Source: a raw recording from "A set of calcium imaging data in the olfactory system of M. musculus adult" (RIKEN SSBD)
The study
The authors use in vivo two-photon GCaMP imaging of sensory neurons in the olfactory epithelium, their axon terminals in the bulb, and mitral/tufted cells, comparing activity during nasal airflow and during odors.

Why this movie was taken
It is one trial of many in a series on mechanosensory (airflow) responses, not chosen for its content. It is thought to show olfactory sensory neuron cell bodies in the epithelium of a living mouse; the site and an odor of unknown identity are inferred from a folder name. GCaMP (variant not recorded) is brighter when calcium rises. Artificial sniffing, inferred at one cycle per 0.6 s, is probably followed by odor; stimulus times were not recorded, and onset near 49 s is only inferred from other sampled trials of the series. Both panels show the same 509 x 24 µm strip, 0.66 µm per pixel. Top: fluorescence (gray), lightly smoothed. Bottom: dF/F against the 42-47 s mean, 3 µm blur: black no change, red +18%, yellow +48%, white +90% or more, blue -15%, cyan -30%. 282 frames, 0.106 s apart, each the mean of 3 scans, cover 30.0-59.8 s of a 60 s recording. There is no motion or bleaching correction, and airflow may move the tissue.

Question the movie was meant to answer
Does fluorescence in these cell bodies change during artificial sniffing or during the probable odor period, and if so when and where?

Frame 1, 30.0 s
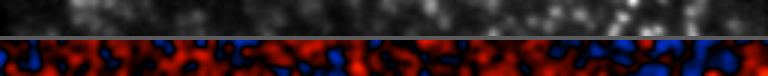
Olfactory sensory neurons, the cells probably filmed here, are bipolar: a dendrite ends in cilia in the nasal mucus, and an axon runs to a glomerulus in the bulb. In other work, an odorant receptor acts through Golf and adenylyl cyclase III to raise cAMP, which opens CNG channels. Calcium enters, a calcium-activated chloride current adds depolarization, and spikes open voltage-gated calcium channels in the soma. Some of these neurons also respond to air pressure through the same cAMP cascade, so the trial asks whether artificial sniffing alone raises somatic calcium, and whether a probable odor later adds to it.

At this moment the neurons appear to be near resting calcium. GCaMP shows rounded, soma-sized spots, more crowded and brighter toward one end of the strip; that brightness could reflect expression, depth or resting calcium, and does not by itself mean firing. Against the 42-47 s reference, changes are weak and patchy, mostly within about 20% either way. Small increases dominate much of the strip, while decreases cluster around the brightest cells. These patches do not clearly follow single somata, so photon noise, slight tissue displacement or slow bleaching could explain them as well as calcium. No cell stands out as strongly active.

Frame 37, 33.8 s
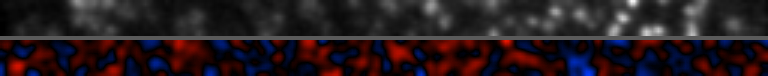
The neurons stay near resting calcium with no sustained response, but the tissue already follows the sniff rhythm. Averaged along the strip, fluorescence rises and falls by about 2% either way every 0.6 s from the first cycle on, so artificial sniffing is almost certainly under way. The GCaMP-bright somata keep their places and relative brightness, and photon noise, strongest in dim tissue, supplies most of the patchy flicker on top of the rhythm.

The ripple looks more like airflow shifting the tissue slightly in depth than like calcium. The dim, diffuse GCaMP patch and many other cells brighten together, while a few sharply focused bright somata dim at the same moments, each by about 4-5%, as if one plane moved into focus while another left it. This explains the mild decrease that recurs at some of the brightest cells; they also sit about 3% below reference on average, which a small lasting displacement could produce.

Airflow is not driving a large, lasting, cell-specific calcium rise here. In awake mice some of these somata do follow single breaths (PMC9354957), so a small sniff-locked calcium change may be present, but it would share its rhythm with the movement and cannot be separated from it.

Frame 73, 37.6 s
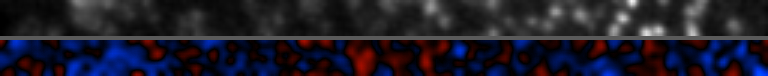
The neurons show no activation over this interval, and their mean fluorescence barely changes; it keeps swinging with each 0.6 s sniff cycle. Averaged over whole cycles, the strip stays within about 0.5% of reference, so calcium does not fall across the tissue. The widespread decreases at 37.6 s, including those in the dim, diffuse GCaMP patch, belong to the darker half of one cycle: the patch and the other dim cells darken, while the focused somata that dimmed in the bright half recover. At 33.8 s the strip was in the bright half, hence the apparent loss between the two moments.

The opposite changes in neighbouring cells again favour a small airflow-driven focus shift over a shared change in calcium, excitation or collected light. The size of the ripple is steady, near 1.8%, so nothing suggests that a sniff response builds up or adapts.

A neuron held depolarized by airflow should depart from its neighbours over several cycles. None does: over two-cycle averages no region moves more than about 7%. This limits cell-specific changes during this stretch but cannot reveal a steady elevation that the reference period shares.

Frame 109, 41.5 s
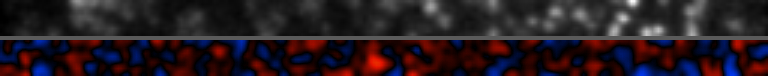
The neurons again show no clear activation, and the sniff-rate ripple continues unchanged. Beneath it the strip sags by just under 1% for about two cycles, near 38.4-39.6 s, and then returns to reference. The wider decreases near 38.9 s combine this small sag with the dark half of a cycle; the increases at 40.2 and 41.5 s fall in bright halves, when dim cells brighten and some focused bright somata lose several percent.

A sag this shallow, brief and spread along the strip is more likely a small movement or a light change than a synchronous calcium fall, though its cause is not recorded. Its reversal shows that it is not bleaching. The brightest somata keep their places and none departs on its own.

One dim mid-strip spot brightens at 40.2 and 41.5 s, reaching nearly 20% at 41.5 s, but it falls back within about 0.2 s and returns close to reference between these moments. It lies in tissue that swings about 4% with each sniff, so the ripple plus noise on a low baseline explains it better than an active neuron, whose somatic GCaMP signal would normally outlast one sniff cycle.

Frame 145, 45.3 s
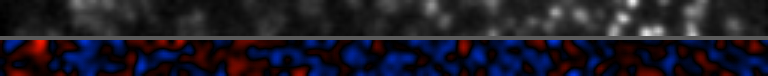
The neurons remain near resting calcium, and no soma becomes active. The mid-strip spot seen at 41.5 s does not return as a sustained signal, though a small, brief transient cannot be excluded.

From 42 s the neurons are compared with a mean that includes these same moments, so increases and decreases must roughly balance, and over whole sniff cycles they do, to within about 0.3%. If sniffing is already holding calcium steadily high, that elevation is built into the reference and invisible here.

Within each cycle the strip still swings by about 2% either way. At 44.6 s it is passing from the bright to the dark half, so increases and decreases are mixed; at 45.3 s it is in the dark half, with the diffuse GCaMP patch and the middle of the strip slightly low, while the bright somata that move in counterphase are slightly high. The somata keep their places. This pattern repeats sniff after sniff, so it points to slight airflow-driven movement in depth rather than a coordinated calcium fall.

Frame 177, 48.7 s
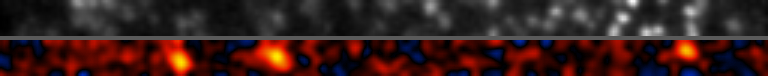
Three neurons begin a calcium rise here, the first signals in this trial that are cell-specific. Until about 48.4 s the tissue shows only the sniff-rate ripple and noise. At 48.5 s three soma-sized spots stand about 10-20% above reference, and by 48.7 s about 40-50%. Two lie in the dim tissue, and the third falls on one GCaMP-bright soma, while the soma beside it and the other bright cells barely change and all keep their places. That selectivity argues against a light fluctuation or a shift of the whole tissue.

The rise develops within about 0.3 s, fast enough for cAMP-gated depolarization and spiking to bring calcium into the soma. Sparse recruitment would suit an odor, since each mature sensory neuron typically expresses one receptor type, and the timing is close to the inferred onset near 49 s. It starts in the trough of the sniff ripple, just as the strip begins its regular brightening, so one particular sniff may be carrying the first odor in. A change in airflow could also recruit a subset, and persistence is still untested.

The milder, broad increase at 48.7 s reaches about 3% in cells that do not respond, the size and timing expected of an ordinary sniff cycle, so it does not mark wider activation. Tissue next to the two dim cells brightens more, probably with their out-of-focus light.

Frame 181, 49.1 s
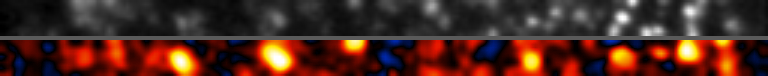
The three early neurons keep gaining calcium and others join them, so this is now a clear activation of a subset of cells. Within 0.4 s the first three climb from about 40-50% to roughly 80% or more above reference. A GCaMP-bright soma and a cell at the strip's edge start rising by about 48.8 s. A fainter soma nearby and cells toward the strip's bright end follow by about 48.9 s, several reaching about 40-60% by 49.1 s. Other somata, including bright immediate neighbours, stay near baseline and none shifts place; the sniff-rate movement changes brightness by only a few percent, far too little to explain these rises.

The stagger probably reflects differences in receptor sensitivity or in stimulus delivery as odor builds up in the mucus. It is not chance: in two other trials at this site the same three cells lead the same followers by about 0.2-0.5 s. The continuing rise fits sustained cAMP-driven depolarization and spiking, with GCaMP kinetics smoothing it. Odor is likely given the timing, but a stronger airflow is not excluded.

The faint increase along the rest of the strip fades and starts to return by 49.1 s, on the usual sniff schedule, so it is not part of the cells' response.

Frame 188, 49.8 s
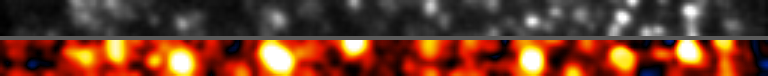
The responding neurons keep gaining calcium, and recruitment extends to weaker cells. The three early neurons reach the +90% display ceiling by about 49.2 s, but their fluorescence keeps rising beneath it: the two in dim tissue pass from roughly 100% to about 170% above reference by 49.8 s. The fainter soma near the GCaMP-bright group jumps from about 60% to the ceiling by 49.2 s, and the cell at the strip's edge follows by 49.3-49.7 s. Their bright neighbour climbs more slowly, from about 50% to 65%. Such unequal responses could reflect receptor sensitivity, but resting calcium and out-of-focus light also scale dF/F.

Within the dim, diffuse patch two spots rise to about 45% at 49.2 s and then to about 75% and 60% at 49.8 s, so they are responders rather than noise. Several bright somata still barely respond.

Many cells climb in steps about 0.6 s apart. Part of this is the continuing sniff-rate movement, which brightens the non-responding tissue at the same moments and explains the broader rise at 49.8 s. The bright soma that hardly follows that movement rises more smoothly, as slow GCaMP would if each sniff added to calcium not yet cleared. The ripple in non-responding tissue keeps its earlier size, so no change in airflow accompanies the activation, which favours odor as the cause.

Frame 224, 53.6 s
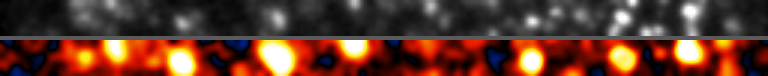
The responding neurons reach their highest calcium about 3 s after the first rises, and most then begin to lose it. The strongest cells stay at the display ceiling, but fluorescence beneath it peaks near 51.5-52 s: one early dim-tissue neuron and the cell at the strip's edge reach roughly 220% above reference and have eased to about 210% and 190% by 53.5 s, while the other early dim-tissue neuron holds its peak. One dim-patch spot, earlier the stronger of two weak responders, reaches the ceiling by about 51 s and proves a slow riser. The GCaMP-bright soma climbs to about 83% by 51-52 s and slips to 75%. The climb fits odor build-up over several sniffs or slow GCaMP summation.

Weaker cells pass their peak more clearly. The other dim-patch spot falls from about 75% near 51 s to 55%, a bright-end cell from about 75% to 45%, and a mid-strip soma from about 35-40% to 25%. Calcium-calmodulin feedback on CNG channels and altered phosphodiesterase activity contribute to adaptation in these neurons (PMC7198493) and could act here, as could falling odor. Non-responding tissue loses only 1-2% meanwhile, so shared background explains little of it.

The response outlasts about six further sniff cycles, which fits sustained or repeated drive, probably odor, rather than one brief burst.

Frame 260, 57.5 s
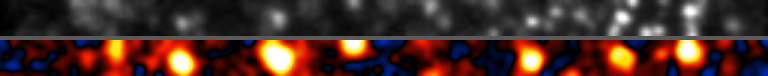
Calcium now falls in all the clear responders, strong and weak, at different rates. The strongest somata still reach the display ceiling, but their fluorescence beneath it declines: roughly from 210% to 155% and from 225% to 195% in the two early dim-tissue neurons, from 190% to 120% in the strip-edge cell and from 140% to 110% in the fainter soma near the bright group. The narrowing of their saturated areas reflects the same loss. Averaged over sniff cycles, the slow riser in the dim patch drops from the ceiling to about 70%, its weaker neighbour from 55% to 30%, and the GCaMP-bright soma from 75% to nearly 60%. A bright-end cell that once stood near 75% falls from 45% to about 10%, close to the surrounding tissue.

Non-responding tissue dims by only about 2%, so shared background cannot explain these losses. The slow riser also swings by about 10% either way with each sniff, as the movement ripple rides on its brighter signal; a sniff-locked calcium component is possible.

The fall takes several seconds and shows no sharp break, which suggests drive that wanes rather than stops at once: adaptation of CNG channels, cAMP breakdown or slow odor clearance are all possible, and slow GCaMP decay would blur them. Without the odor offset time, adaptation during the stimulus cannot be separated from recovery after it.

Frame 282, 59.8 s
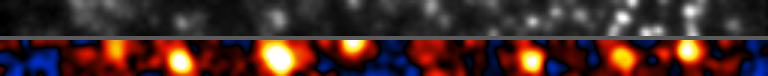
The neurons go on losing calcium to the end of the recording, about 11 s after the first rises, but the strongest remain well above rest. Five somata still reach the display ceiling; beneath it their fluorescence has fallen to roughly 95-175% above reference, from peaks of about 155-225%. The GCaMP-bright soma eases to just over 50%.

The slow riser in the dim patch seems to rebound at 58.2 and 59.4 s, but these are bright halves of successive sniff cycles. Averaged over cycles it declines steadily, from about 70% to 60%, and the drop to about 40% in the last frame is a low point of one swing. Its weaker neighbour, now near 20%, and the non-responding tissue brighten at the same moments, so airflow-driven movement accounts for much of the swing, although a sniff-linked calcium component may add to it.

Some of the weaker responders have nearly recovered. Two bright-end cells that once stood about 50-75% above reference are now at about 7-10%, against 2% in non-responding tissue. Their return shows that the drive has waned enough for calcium clearance to win in these cells, while the strongest are still on the way down.

The trial thus shows calcium rises in a subset of cells from about 48.5 s, probably odor-driven, and before that a sniff-rate ripple best explained by movement but no clear cell-specific response.

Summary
Olfactory sensory neurons, the cells probably imaged here, detect odor with cilia in the nasal mucus. In other work, odorant receptors raise cAMP, CNG channels open, and depolarization and spiking bring calcium into the soma, where GCaMP reports it; airflow can engage the same cascade in some cells (PMC7198493). From 30 to 48 s the neurons showed no sustained cell-specific response, but fluorescence rippled by about 2% either way every 0.6 s, so sniffing was almost certainly already running. Many cells brightened while a few focused bright somata dimmed, which points to slight tissue movement in depth. From 48.5 s three somata rose, reaching 40-50% above reference at 48.7 s, and others joined within about half a second while bright neighbours stayed near baseline. Calcium peaked near 51-52 s. At 53.6 s about eight cells stood 50% or more above reference, with several weaker ones, and most were already declining. By 59.8 s five somata were still roughly 95-175% above reference, while two weaker cells had returned almost to baseline. A sustained but waning, probably odor-evoked cAMP response fits this pattern.

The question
For the probable odor period the answer is yes. The 48.7 s frame shows three early cells, 53.6 s the wider set, and 59.8 s persistence in the strongest. Responders lie along most of the strip, beside unresponsive somata. The sniff ripple in non-responding tissue keeps its size across the onset, so odor is more likely than a change in airflow, but stimulus times were not recorded.

For artificial sniffing, fluorescence does change with each cycle, as the contrast between 30.0 s (bright half) and 37.6 s (dark half) shows. The opposite changes in neighbouring cells make movement the best explanation, and no soma shows a large or lasting rise. This does not show that these cells are insensitive to airflow: in other work about half of glomeruli respond to airflow (reviewed in PMC13116878), a steady elevation would be hidden in the 42-47 s reference, and a small sniff-locked calcium signal could lie within the movement ripple.

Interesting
1. Cells rose at staggered times, from about 48.5 to 49.1 s, with one reaching the ceiling only near 51 s. The same order appears in two other trials at this site, so the stagger belongs to the cells or their position rather than to noise. Receptors may differ in sensitivity, or odor may arrive unevenly. The stagger is fairly certain, its cause is not. Trials at several concentrations, with odor delivery measured, would separate these.

2. Nearly all responders declined from about 52 s, at different rates: one early neuron lost under a quarter of its peak rise, another nearly half, and two bright-end cells almost all. This could mean cell-specific adaptation, or odor clearing below the threshold of less sensitive receptors. The unequal decline is fairly certain, the cause open. A known odor offset, longer recordings and blocking CNG-channel feedback would test it.

3. Several GCaMP-bright somata barely responded, whereas some dim ones rose strongly. Bright cells may express other receptors, have high resting calcium or carry more indicator; a low baseline raises dF/F, while the unsubtracted detector offset lowers it in dim cells. The contrast is clear, the explanation open. An odor panel, forskolin to raise cAMP directly, and a calcium-independent reference fluorophore could distinguish these.

